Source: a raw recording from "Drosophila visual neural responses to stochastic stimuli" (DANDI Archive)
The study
The authors manipulate ion channel expression in single neuron types of the fly's motion-detection circuit and ask how input timing sets the speed tuning of direction-selective T4 (light edges) and T5 (dark edges) cells.

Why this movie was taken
It is one of many recordings of T4/T5 activity across manipulated and control genotypes. Its label (T4T5_GC6f_Mi1) suggests a genetic control: Mi1 driver, no manipulation. A living female Drosophila's optic lobe is imaged by two-photon microscopy (930 nm); T4 and T5 express GCaMP6f, brighter when calcium rises. Left panel: fluorescence, fixed contrast. Right panel: dF/F against each pixel's 25th percentile in this clip, -56.1% (black) to +434.5% (white), dim pixels damped. Visual stimuli were used in the session, but what was shown during this clip, and when, is not stored. Clip: 0 to 59.69 s, 195 frames, 4 raw frames averaged each (about 0.31 s), the first 780 of 12,762 raw frames. Times assume 13 Hz; a series header says 3 Hz, taken as an error. Spatial scale and orientation unknown; 1 px smoothing. Stored frames appear motion-corrected (black margins or jumps possible); no bleaching correction. Stripes or uniform flicker are probably stray stimulus light.

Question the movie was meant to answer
In this control fly, does T4/T5 calcium change during the session, and if so where, when and how strongly?

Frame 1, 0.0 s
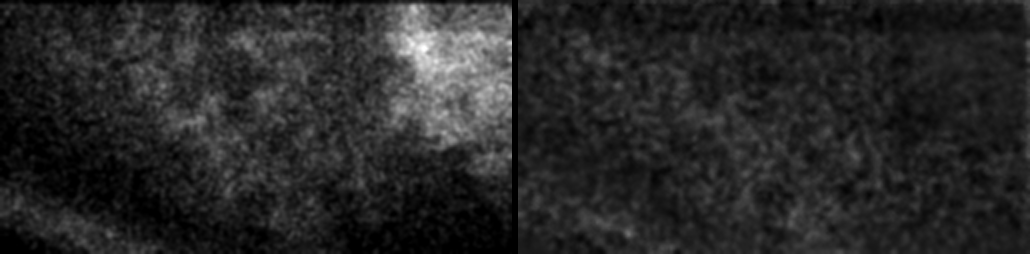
T4 and T5 cells are the fly's first strongly direction-selective motion neurons. From other work, T4 dendrites in the medulla compare Mi1 and Tm3 input with slower, spatially offset input from cells such as Mi4 and Mi9, so they respond to light edges. T5 dendrites in the lobula do the same for dark edges using Tm cells and CT1. Both send axons to the lobula plate, where four layers each carry one preferred direction. Depolarisation opens voltage-gated calcium channels, and GCaMP6f reports the calcium that enters. The study alters channels in input neurons to shift their timing and tests whether T4/T5 speed tuning follows; this presumed Mi1 control should show the unmanipulated circuit.

At the start, the T4/T5 processes seem to be near resting calcium. dF/F is low and grainy almost everywhere, with only a faint, patchy lift in the broad, dim tissue and in the thin strip at its edge, barely above photon noise. The brightest mass is flat in dF/F, so its brightness probably reflects dense or strongly labelled processes or cell bodies rather than activity. The broad, mottled region is probably neuropil, but without scale or orientation I cannot assign medulla, lobula or lobula plate.

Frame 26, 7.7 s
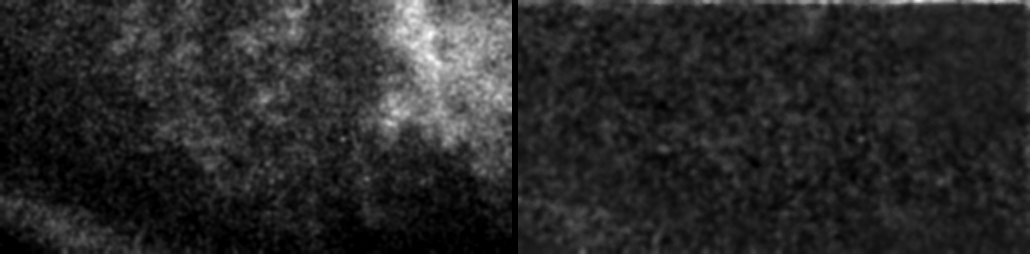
A few T4/T5 processes probably had two very brief calcium rises, while the rest of the population stayed near rest. At 5.2 s two neighbouring patches in the mottled, presumed neuropil, beside the bright mass, rose in both raw fluorescence and dF/F, one by almost 90%. They reached this level within one 0.3 s step and were back near baseline by 6.2 s. At 6.8 s a weaker rise of about 60% appeared in the same part of the neuropil, and only a faint trace remained at 7.7 s. A jump followed by a decay of under a second suits GCaMP6f following a short depolarisation, and the confinement suits the retinotopic layout of T4/T5, where neighbouring columns view neighbouring points in space. Spontaneous or weak local input is more likely than a shared visual event, because none of the other control flies responded at these times.

Tissue movement remains the main alternative for such small signals: the bright mass also shifted slightly with little dF/F rise, so the patches may have drifted into focus. The dF/F line along the border is a registration artefact. No sustained, population-wide response has appeared.

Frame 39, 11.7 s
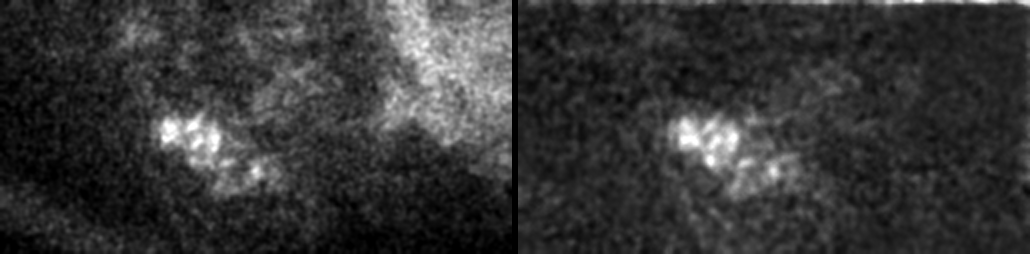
A connected group of T4/T5 processes has switched on strongly, the first large response of the clip, and the active zone is already travelling. This part of the presumed neuropil was near baseline at 11.1 s; at 11.4 s a few beads lit up near the neuropil's free tip, and by 11.7 s a row of bead-like spots farther along its margin had risen several-fold in dF/F, reaching the top of the scale. The cells went from rest to high calcium within about 0.3 s, as expected when many depolarise together and GCaMP6f follows. A fainter rise reaches back toward the bright mass, which itself changes little.

The beads are probably clustered terminals or dendrites of neighbouring columns. A shared visual edge is the likely drive: all five other control flies from the same study also began a strong response at about 10 to 12 s, so the event follows the session's timetable rather than one fly's spontaneous activity. The tissue moved far less than the active zone did.

The marginal strip roughly doubled in brightness from 8.0 s and faded over the next three seconds. It did so while the mass hardly moved, so its T4/T5 processes probably also had a calcium rise. Small patches at 10.5 and 11.1 s were brief and may be separate activity.

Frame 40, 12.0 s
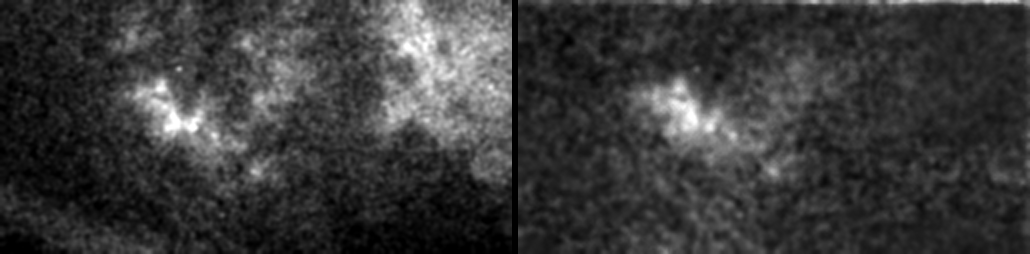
The wave of calcium keeps moving through the T4/T5 population. The strongest signal now lies farther along the neuropil's margin, away from the tip where the response began, and has extended beyond the beads of 11.7 s, while the processes that lit up first have dimmed to a few weak spots. The active zone has advanced by a similar distance in each 0.3 s step since 11.4 s. Peak dF/F remains at the top of the scale, and the separate beads have merged into a more diffuse patch.

The optic neuropils are arranged in retinotopic columns (PMC5582866), so an edge moving across the fly's view would recruit neighbouring columns one after another, with the first already clearing calcium as the next join. A sideways slide of the tissue does not explain it: the bright mass moved by only a small fraction of the distance the activity covered, and one bead at the dimming end stayed nearly in place. A faint ring at the mass's border, perhaps a cell body with a GCaMP-poor nucleus, shows that focus can still vary locally.

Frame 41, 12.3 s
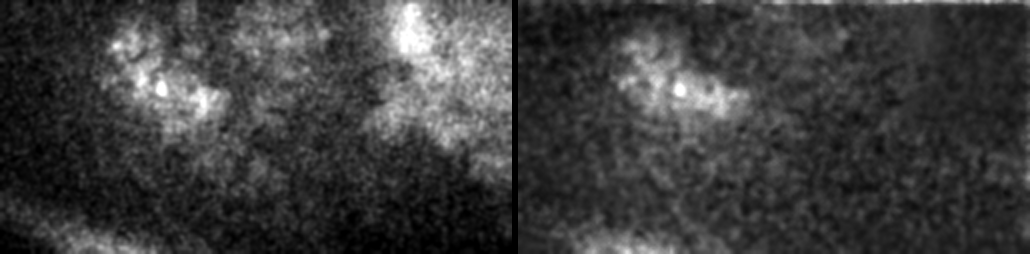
The active zone advances again through the T4/T5 processes, in the same direction and at about the same rate as in the previous steps. The dense core of 12.0 s has broken up as its processes lose calcium, moderate dF/F extends farther along the neuropil's margin, and one compact spot, perhaps a single terminal or varicosity, stands out at the top of the scale. Retinotopic neighbours are probably joining as earlier ones decay, as a moving edge predicts.

The marginal strip is now switching on too. Its raw signal and dF/F rise first at the end of the strip nearer the mass's side of the field, while its far end is still at baseline. A new focal plane would be expected to brighten the strip together, and the mass has hardly moved, so this is probably a real calcium rise in a second T4/T5 compartment seeing the same edge. The strip could be a dendritic layer, but its identity is not shown here.

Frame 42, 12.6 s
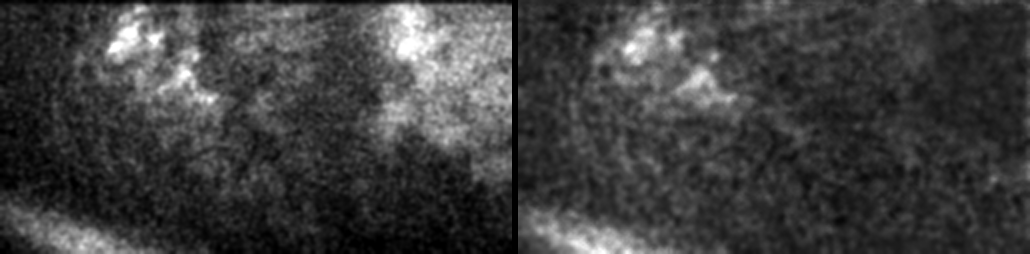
The travelling response of the T4/T5 population goes on, about a second after it began, and two compartments now carry it. In the neuropil, the leading processes have brightened near where the field cuts the tissue off, while a branched patch behind them still holds calcium and the starting tip has gone dark. The gap between the two clusters probably reflects separate terminals or dendritic tufts of neighbouring columns. The compact spot of 12.3 s has faded; a local focal change may have hastened that.

The marginal strip has brightened along all its visible length, with the rise passing from the end that lit first toward the other. Its signal grew roughly in place rather than sliding into view. Its processes are therefore probably being recruited in sequence as well, as expected if neuropils with matching retinotopic maps are driven by one edge. The bright mass rose only slightly, by about a tenth in raw signal, which could be weak activity or glow from its neighbours.

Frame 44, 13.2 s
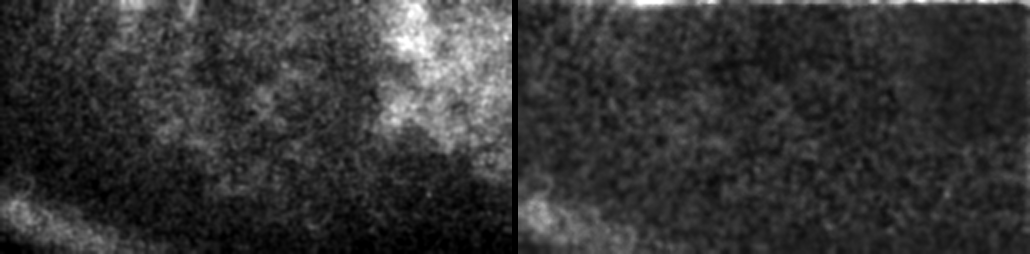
The T4/T5 wave has run its course in this field, and the population is returning to rest. At 12.9 s the last active processes sat where the field border cuts the neuropil, and by 13.2 s the same tissue is near baseline. The front had crossed about 60% of the field's height in 1.5 s at a steady rate, so the response ended here mainly because the active columns passed out of view. Columns behind the front had already cleared their calcium: most sites stayed above half their peak for only about 0.7 s. That suits a passing edge that drives each column briefly, after which calcium is pumped out or buffered and GCaMP6f releases it.

The tissue itself moved very little, so displacement is not the reason for the loss. The near-white dF/F along the border mainly reflects very low baselines there. The marginal strip peaked at 12.9 s at more than twice its raw brightness of a second earlier, with the peak now nearer its far end, and is dimming along its whole length by 13.2 s. Its calcium therefore rose and fell as a brief wave too.

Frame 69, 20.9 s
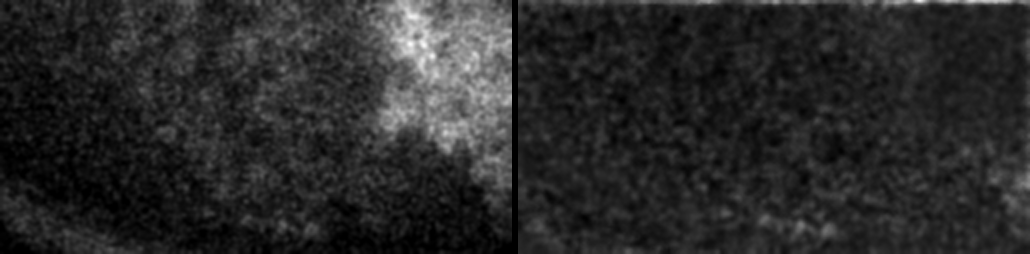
The T4/T5 population stayed close to resting calcium for these eight seconds, with only weak, local rises, so the strong response near 12 s did not carry over into sustained activity. Average dF/F in the neuropil in fact drifted down. A small patch near the bright mass lifted modestly at 14.5 s, flickered through 15.7 and 17.2 s, and was lost by 18.2 s. A short row of beads at the neuropil's free tip, where the first response began, rose at 16.6 s, peaked near 90% at 17.8 s and returned faintly at 20.9 s. These processes were probably mildly active, either spontaneously or through weak visual drive, although refocusing is possible for such small gains.

The strip's brightness decayed toward baseline over a few seconds after 13 s. The darkest tissue stayed about a fifth brighter than before 8 s, and the same lasting step appears in the other control flies. That is probably stray light from a brighter screen. If so, the response near 12 s followed a moving light edge, which would make T4, the ON cell type (PMC7069908), its likely source. Flickering dF/F at the mass's tip tracks its shifting outline, so movement probably explains it.

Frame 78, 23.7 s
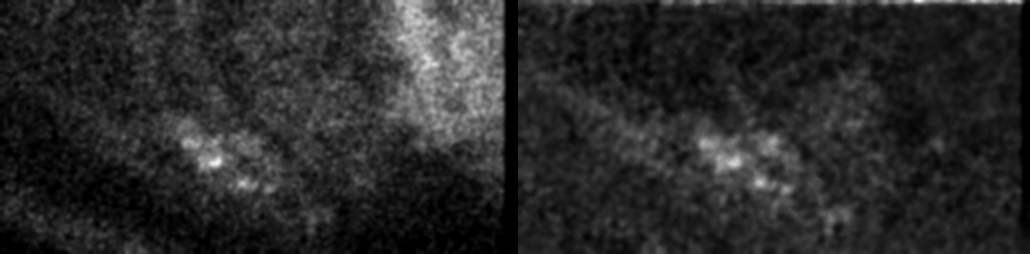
A second T4/T5 wave has started, from about the same place and in the same direction as the first, after roughly ten seconds near rest. The faint beads seen from 16.6 s had gone by 21.5 s, and through 22.8 s the neuropil sat at some of the lowest calcium of the clip so far. By 23.4 s a forked row of beads near the free tip was several-fold brighter in raw signal and dF/F. Such a fast rise suits many neighbouring terminals or dendrites depolarising together.

By 23.7 s the active cluster lies deeper in the neuropil and is broader, with a fainter band reaching away from the bright mass and a weak lift toward it. Sequential recruitment of retinotopic neighbours is the better explanation: the mass moved only a little between these frames, far less than the active zone. Shared visual drive is likely, because four of the five other control flies also responded at about 23 to 24.5 s. The marginal strip, which took part near 12 s, has not brightened.

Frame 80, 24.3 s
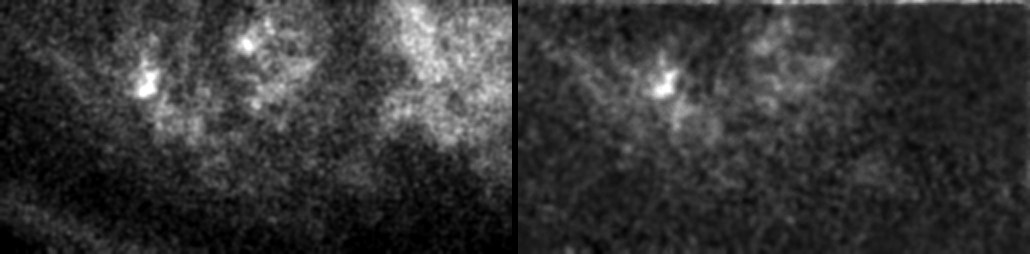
The second T4/T5 wave is advancing, and it now runs in two parallel bands of processes. At 24.0 s the beads had become two bright clusters. By 24.3 s one compact spot, at the top of the dF/F scale, lay farther along the neuropil's margin, trailed by a weaker branched patch. Retinotopic neighbours driven in turn by a moving edge would produce such an advance, with the first columns decaying behind it. The pace matches the first response, covering a little over 40% of the field's height per second.

A separate group nearer the bright mass first appeared as a diffuse band and is now a loose arc of spots with moderate dF/F. It could be another layer or compartment seeing the same edge; the frames do not show which. The bright mass moved only slightly while the front covered a large part of the field, so a slide of the tissue is unlikely. The first beads have dimmed almost to baseline within 0.6 to 0.9 s, close to the time single sites took to fall in the first response.

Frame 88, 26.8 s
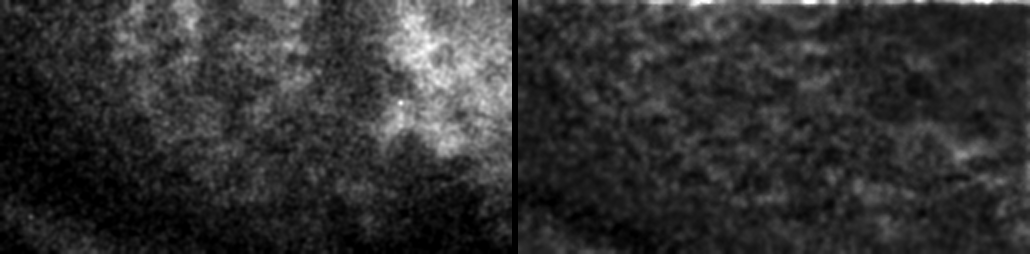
The second T4/T5 wave has ended, leaving a weak diffuse lift rather than full rest. At 24.6 s the leading cluster had moved on toward the border that cuts the neuropil, and at 24.9 s the front reached it, which continues the straight path it had followed since 23.4 s. The group nearer the bright mass sharpened into compact spots and then faded with it. This supports sequential recruitment by a moving edge, in the same direction as the first response and at nearly the same rate.

Most of the bright gain was lost by 25.2 s, as expected when drive ends, calcium is cleared and GCaMP6f releases it. The neuropil's average dF/F nevertheless stayed at roughly 35 to 40% through 26.8 s, against about zero before the wave, with its mottled texture plain in raw signal. The cells may keep some residual calcium, although the bright mass was also displaced from about 26 s, so part of this lift may be tissue movement. The streaky dF/F at the mass's lower edge accompanies that shift and is probably movement. The marginal strip did not respond this time, so it does not join every wave.

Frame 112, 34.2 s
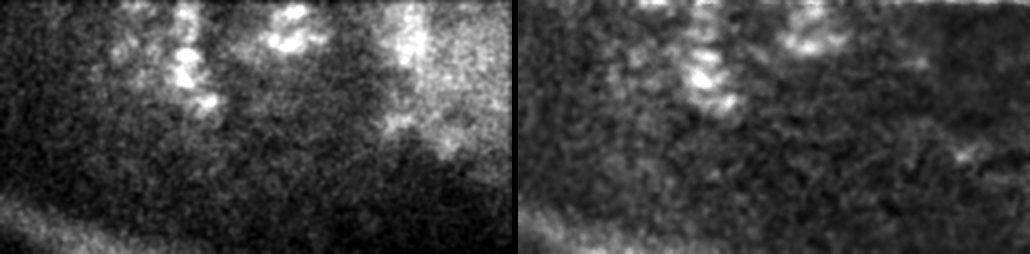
A third strong T4/T5 wave has begun, and it enters from the opposite side of the neuropil. The lift left by the second wave shrank to about 15% by 30 to 32 s. A faint rise at 32.9 s was followed at 33.5 s by a bright spot where the field border cuts the neuropil. By 33.8 s a chain of beads below it had risen, and by 34.2 s both this chain and a compact cluster nearer the bright mass were strongly raised in raw signal and dF/F, with dark neuropil between them. The chain led and the nearer cluster peaked about 0.3 s later.

The marginal strip rose from 32.9 s and peaked at 33.5 to 33.8 s at well over twice its raw brightness of 32 s, just before the wave crossed the neuropil. Its peak moves along the strip in the reverse of the order seen near 12.6 s, so it is probably real activity rather than refocused tissue.

The background glow had fallen after the second wave, here and in the other control flies, so that wave probably followed a dark edge, which would favour T5 (PMC7069908). All five other flies also began a third response at about 33 to 34 s, which makes a shared stimulus timetable very likely.

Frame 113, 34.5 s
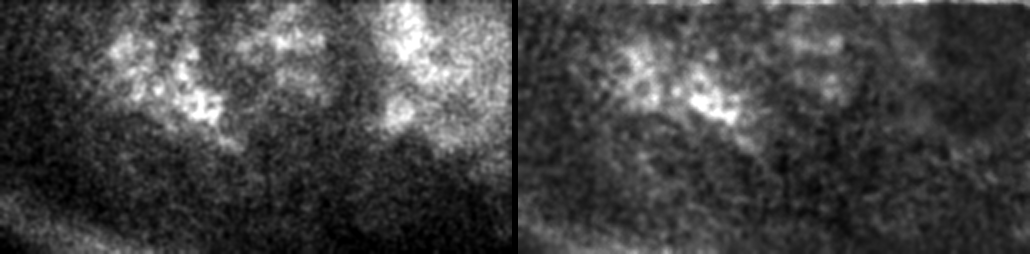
The third T4/T5 wave advances from the cut side of the neuropil toward its free tip, the reverse of the first two. The beads of 34.2 s have given way to a compact, branched cluster farther in, still at the top of the dF/F scale. A broader patch of processes away from the bright mass has risen to a moderate level in both raw signal and dF/F, and the group nearer the mass has weakened into diffuse patches as its cells lose calcium. An edge moving across the view in the opposite direction would recruit the columns in this order.

Tissue displacement cannot produce it. The bright mass did shift by a few percent of the field's height, but its movement was opposite to that of the active zone and much smaller. The marginal strip is dimming, first at the end that lit first and later at the end nearer the mass's side. It too is being crossed in the reverse of its earlier order, which strengthens the reading of one moving edge seen by two compartments.

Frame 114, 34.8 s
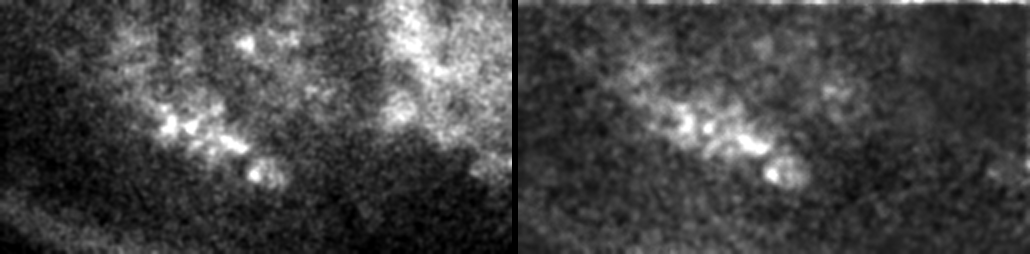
The third T4/T5 wave has reached the neuropil's margin, where a row of compact processes now carries calcium at the top of the dF/F scale, close to the peak of the whole response. The broader patch farther from the bright mass has mostly faded, and beyond the row, nearer the free tip, a ring with one very bright spot has risen in both raw signal and dF/F. It could be a loop of terminals or varicosities, or a cell body with a GCaMP-poor nucleus. The group nearer the mass has weakened further as its cells clear calcium.

The active zone continues along the line it has followed since 33.5 s, from the cut side toward the tip, so columns seeing successive points of the view are probably being driven in turn. The ring lies just ahead on that line, as newly activated processes should, although a new lobe at the mass's lower edge leaves room for some local refocusing. The marginal strip is almost back to its earlier level, its own wave having passed.

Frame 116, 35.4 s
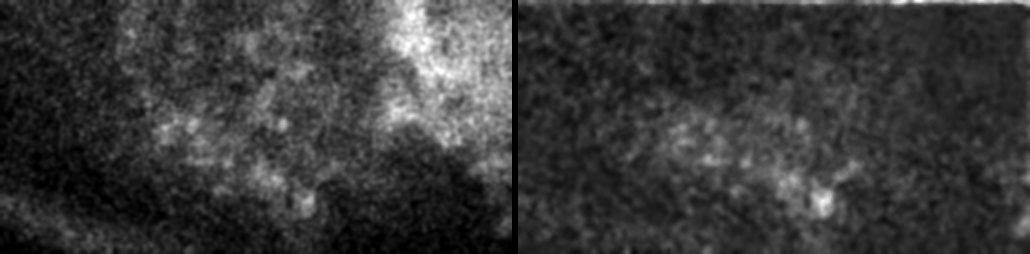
The third T4/T5 wave is finishing at the neuropil's free tip, where the first two waves began. At 35.1 s the beads at the older end had already dimmed, while a hooked cluster where the ring lay stayed at the top of the dF/F scale and a new patch rose just beyond it. By 35.4 s the hook had fallen to a weak lift, leaving that end patch, itself dimmer, as the main active site.

The bright mass stayed almost still across these steps, and several beads kept their places as they faded, so the loss is calcium being cleared after depolarisation ended rather than tissue leaving focus. The whole sweep crossed about two thirds of the field's height in 1.9 s at a steady rate, a little over 40% of the height per second, close to that of the second wave but in the opposite direction. Late rise and late decay at the tip are what an edge driving retinotopic neighbours in turn would give. The ring's replacement by a hook makes a cell body less likely than a cluster of terminals or dendrites.

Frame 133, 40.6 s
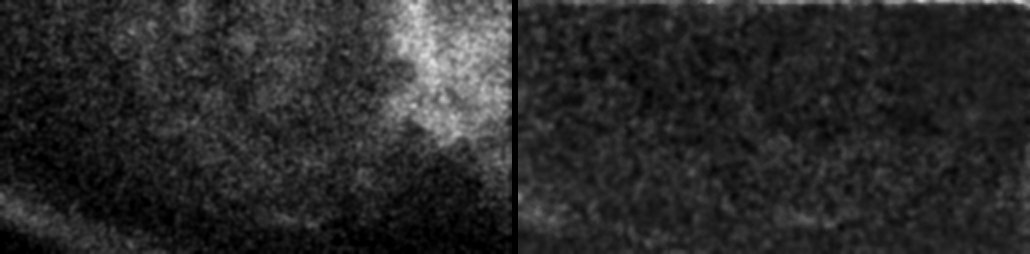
The third T4/T5 response has ended, and a weaker, local one has come and gone. The end patch was lost by 36.3 s, while processes along the margin behind it kept a modest lift that was almost gone by 38.2 s.

After a faint lift at 38.8 s, a patch on the neuropil's margin rose sharply at 39.1 s to about 140% dF/F, with raw signal rising too. At 39.4 s a second bright spot joined it, and a patch beside the mass reached its own peak; it stayed raised through 40.0 s, after the margin had faded. Activity therefore passed along the margin toward the mass, across the direction of the earlier waves. These processes probably depolarised briefly. None of the other control flies responded at about 39 s, so this event does not fit the shared timetable of the strong waves and may be spontaneous, or a local response particular to the view of this fly. By 40.6 s the cells were near baseline apart from a trace at the margin. The tissue was fairly still, so clearance is the likely cause of the fall.

The background glow is raised again after the third wave, here and in the other flies, as after the first, so both probably followed light edges.

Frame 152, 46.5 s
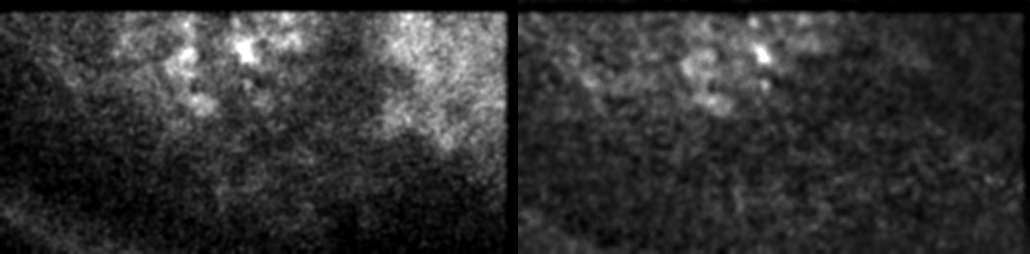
A fourth strong T4/T5 wave has begun after about five seconds near rest, entering from the cut side of the neuropil as the third did. The trace left at 40.6 s faded, and average dF/F stayed near zero through 45.5 s. A faint rise appeared at the field border at 45.8 s, and at 46.2 s a bright column of spots lit up there. By 46.5 s the activity had spread deeper into clustered spots well above baseline in both raw signal and dF/F, one of them at the top of the scale. A weak streak lies farther from the bright mass. Many neighbouring terminals or dendrites probably share the input, and columns nearer the border led.

The new margin shows a registration shift, and the mass lost its brighter ridge, so the tissue has moved slightly. That does not explain gains this large while the mass stays nearly flat. The marginal strip is silent, although it brightened as the third wave entered from the same side. Four of the five other control flies also respond at about 45 to 47 s, so a shared stimulus timetable is well supported.

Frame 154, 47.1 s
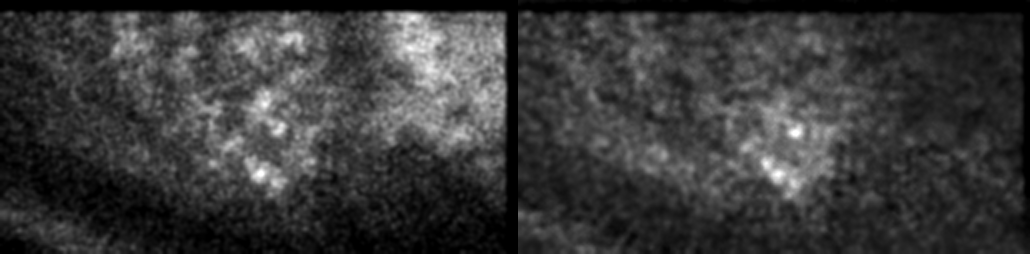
The active zone is advancing through the T4/T5 population: the processes that lit up first are losing calcium while neighbours deeper in the neuropil, toward its free margin, take over. By 46.8 s the initial spots had dimmed and a V-shaped set of beads beyond them had risen in raw signal and dF/F. By 47.1 s the strongest sites were a pair of beads farther along and a compact spot behind them. A weaker streak farther from the bright mass advanced in roughly the same direction, then faded.

This is the same direction as the third wave, at nearly the same rate, a little over 40% of the field's height per second. Several early sites stay visible in place as they dim, and the mass moves little, so a simple slide is excluded. A moving edge crossing neighbouring columns' receptive fields is the probable cause. The main band lies somewhat nearer the bright mass than the path of the first two waves, though the two overlap. Different direction-tuned processes may therefore carry opposite directions, which cannot be settled without knowing the layer. The parallel streak may be another layer or T4/T5 compartment driven by the same edge.

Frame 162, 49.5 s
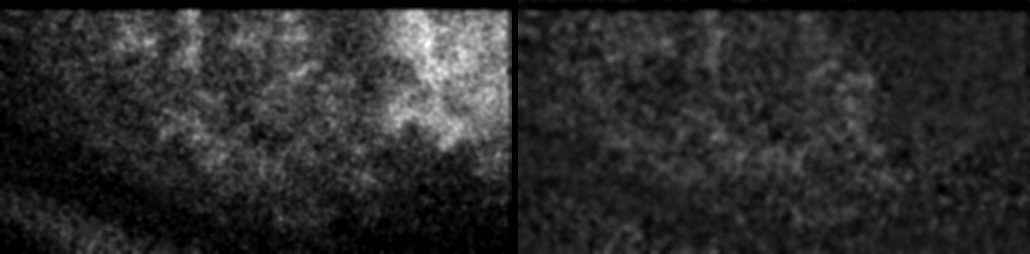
The fourth T4/T5 wave has ended, but the population does not return straight to rest. Most of the bright gain went within one step: by 47.4 s the compact spot had vanished and only a weak, diffuse patch remained around the leading pair of beads. The last-recruited processes thus also faded last, and no new group lit up beyond them, since the front had reached the neuropil's free margin.

A broad, low lift remains. Average dF/F in the neuropil was still about 50% between 47.6 and 49.2 s, roughly half the wave's peak, and was falling by 49.5 s, against about zero before the wave. The mottled texture is plain in raw signal and the mass moved only a little, so this may be residual calcium across many T4/T5 processes, or weak drive that continues after the edge has gone; focal change may add to it. The second wave left a similar tail. Brief patches at 48.3 and 49.2 s stand only slightly above this lift and shift from place to place, so they are too weak to call separate responses. The marginal strip rose only slightly around 47.4 s, far less than with the first and third waves.

